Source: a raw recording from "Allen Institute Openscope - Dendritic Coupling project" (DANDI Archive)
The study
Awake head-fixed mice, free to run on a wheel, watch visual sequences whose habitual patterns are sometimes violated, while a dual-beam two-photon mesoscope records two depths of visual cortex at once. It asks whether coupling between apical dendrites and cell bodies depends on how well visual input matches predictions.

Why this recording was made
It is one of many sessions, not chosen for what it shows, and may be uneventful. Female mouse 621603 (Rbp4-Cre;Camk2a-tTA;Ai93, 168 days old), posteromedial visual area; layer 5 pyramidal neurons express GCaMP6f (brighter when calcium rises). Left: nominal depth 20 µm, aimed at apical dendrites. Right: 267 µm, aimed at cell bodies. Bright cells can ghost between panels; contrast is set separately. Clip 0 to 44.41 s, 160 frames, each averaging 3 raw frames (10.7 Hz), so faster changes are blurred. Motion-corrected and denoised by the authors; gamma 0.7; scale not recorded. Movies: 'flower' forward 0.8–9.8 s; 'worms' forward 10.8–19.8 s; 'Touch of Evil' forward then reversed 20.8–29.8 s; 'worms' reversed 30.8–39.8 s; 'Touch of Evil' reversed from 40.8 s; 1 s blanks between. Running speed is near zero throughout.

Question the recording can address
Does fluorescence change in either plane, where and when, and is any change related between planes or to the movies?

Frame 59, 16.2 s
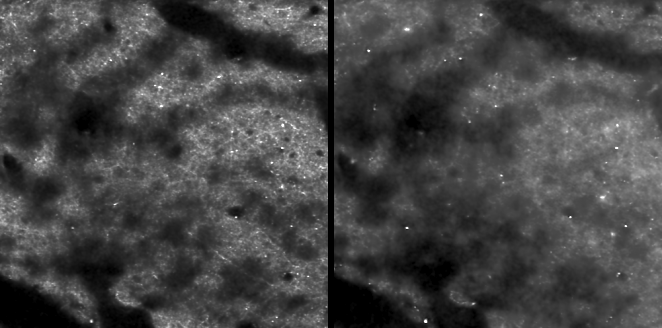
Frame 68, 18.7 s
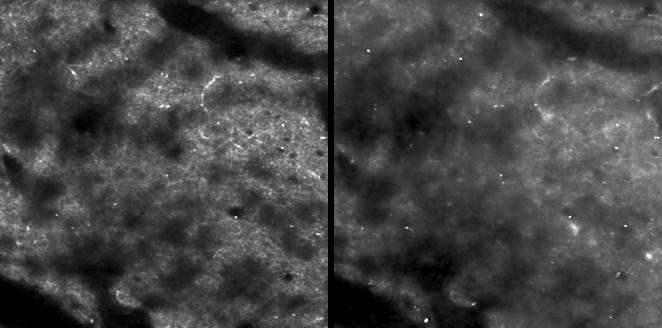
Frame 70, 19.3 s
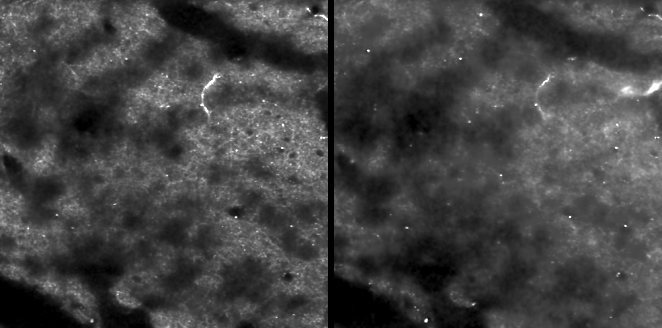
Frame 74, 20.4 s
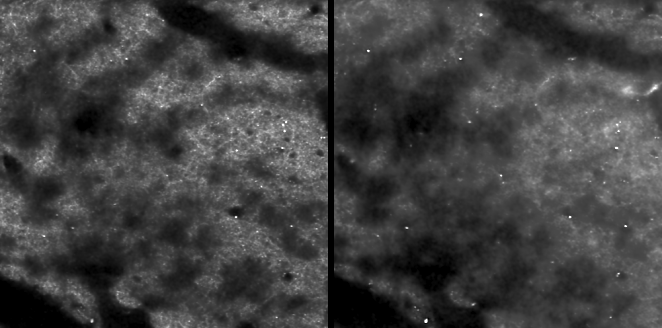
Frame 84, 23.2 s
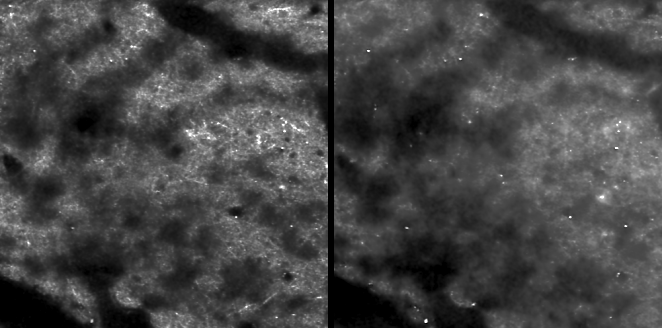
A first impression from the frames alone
One recurring deep-and-tuft pair keeps its partners but its tuft-to-deep ratio varies about twofold. The deep structure fires at 15.9, 21.2, 30.2, 33.2, 38.8 and 44.4 s, and the same six segments rise with it each time (r = 0.95 in the notes). None lies directly above it, so ghosting does not easily explain the pairing. The ratio is lowest at 21.2 and 44.4 s and highest at 30.2 s, when neighbouring tuft branches are also bright. Inference: one neuron spans both planes, and local tuft excitation or inhibition sets how strongly each burst invades the tuft. GCaMP6f nonlinearity, or other neurons' branches overlapping the segments at 30.2 s, could give the same result.

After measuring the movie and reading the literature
Deep dendrite and tuft pair with uneven coupling
A small bright spot about a quarter of a millimetre deep lit up six times together with the same six branch fragments near the brain surface, probably one neuron, and in one of the six events the surface response was only about 0.6 of its usual strength, while the apparently strongest event was partly contaminated by another neuron.

Tests that could not be run come first: no z-stack to trace the branches, no unclipped native-rate data, and only six events, five complete. The claims below concern one pair in one clip.

A small deep spot brightens six times after 15 s, and in 6 of 6 events short branch fragments in the shallow plane brighten with it. Correlating the deep trace with every shallow pixel finds six segments with peak r of 0.90-0.96; shifted traces find none. Almost nothing appears at the spot's own position in the shallow plane, so the pairing is not bleed-through. One layer 5 neuron cut twice is the likely, untraced, explanation. The spot is about four pixels wide, and a related Allen dataset put its layer 5 somata at 375 um, so I read it as a trunk. The pair did not reappear in the one testable movie of the same mouse, at a slightly different depth.

Does the tuft follow the trunk with a fixed gain? The display saturates the deep spot at every peak, so I used unclipped pixels. In 1 of 5 complete events (21.2 s) the tuft peak is 0.6 of usual; 6 of 6 segments fall below their median and 5 of 6 are at their lowest. At 30.2 s it is 1.9 times usual, but only 1.28 in the three segments far from an intruding neuron, which lights up at that event alone. The honest range between the two events is 1.5-2.5 fold in far segments. The 44.4 s event is cut off by the end of the clip and undetermined.

Some measurements weaken this. By summed core signal, 33.2 s is as low as 21.2 s. Choosing one half of the deep spot moves another event's ratio twofold, and the dip in the far segments alone is not significant without 30.2 s (p 0.13). Any denominator error is shared by all segments, so their agreement does not prove a tuft-wide change. Three-frame averaging merges gain with burst duration: 21.2 s is brief, 30.2 s long and multi-peaked. Clipping and averaging could therefore produce part of the variation, though they do not produce the pairing. Motion and focus are stable.

The proposed cause, surrounding tuft activity, is not supported: it was as high at 15.9 s, with an ordinary ratio, as at 30.2 s. Movie effects are untested.

Trunk-tuft coupling with scatter is known: Francioni et al. (PMC6974354) report amplitude correlation of 0.92 over 479 transients, with scatter plots and residuals. What remains new is one example in area PM.

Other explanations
1. Other neurons' branches inflate 30.2 s: well supported for segment (257,232) (patch r 0.72) and possible for its neighbours. Restricting to three far segments cuts the 30.2 s factor from 1.90 to 1.28. Probability that it supplies over half of the excess: 0.65.
2. Denominator error (clipping, 1 px shift, extra left shoulder at 21.2 s): 0.3. For: half-annuli move 15.9 s twofold. Against: 21.2 s stays 0.57-0.62 by peak in all halves.
3. Indicator nonlinearity as one fixed curve: 0.15. Deep peaks 52.7 (21.2 s) and 47.8 (30.2 s) give all-segment ratios differing threefold, far segments twofold; but nonlinearity combined with burst pattern, blurred by averaging, is not excluded (0.3).
4. Neighbouring tuft activity sets the ratio: not supported, 0.1. Local active area 0.91% at 15.9 s with an ordinary ratio, 0.75% at 30.2 s; 0-0.14% at the other four, of which 21.2 s is low by peak and 33.2 and 38.8 s are not. In its favour, 21.2 s has the very lowest local activity (0.0%).
5. Ghosting, motion or focus as main cause: under 0.05.
6. Movie type or onset: 21.2 s is 0.4 s after onset, 30.2 s is in a blank; untestable with six events.

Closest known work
PMC6974354 (opened), Francioni et al. 2019, is nearest: two-plane imaging of L5 neurons in mouse V1; trunk-tuft peak amplitudes correlate 0.92 (9 neurons, 479 transients), sibling branches 0.92, branch-specific events under 3% and limited to small amplitudes; captions describe trunk-against-tuft scatter plots and residuals from a fitted line. Same: tight trunk-tuft pairing with scatter. Different: V1, GCaMP6s for the two-plane data, planes 170 um apart, sparse labelling with reconstruction. Left as new: only one example in area PM with GCaMP6f.
PMC10860604 (opened), Gillon et al. 2024: same consortium, compartments in different mice; discusses context-dependent coupling.
PMC10192216 (opened): L5 soma depth 375 um in V1, supporting that 267 um lies above most L5 somata.
PMC13537764 (opened): frontal L5 tuft versus soma; no per-event trunk-tuft ratio in the passages read.
PMC8425515 (abstract in search only): transfer resistance depends on dendritic depolarization; a possible mechanism only.

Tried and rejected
Deep-to-shallow ghosting, motion and focus. One fixed nonlinearity as sole cause. Local tuft activity as predictor. My first conclusion that 44.4 s is definitely not low: withdrawn, it depends on segment and mask. Recovering the pair in rec_15983840. Not possible here: tracing through a z-stack, unclipped raw values at native rate, pupil or stimulus regression.

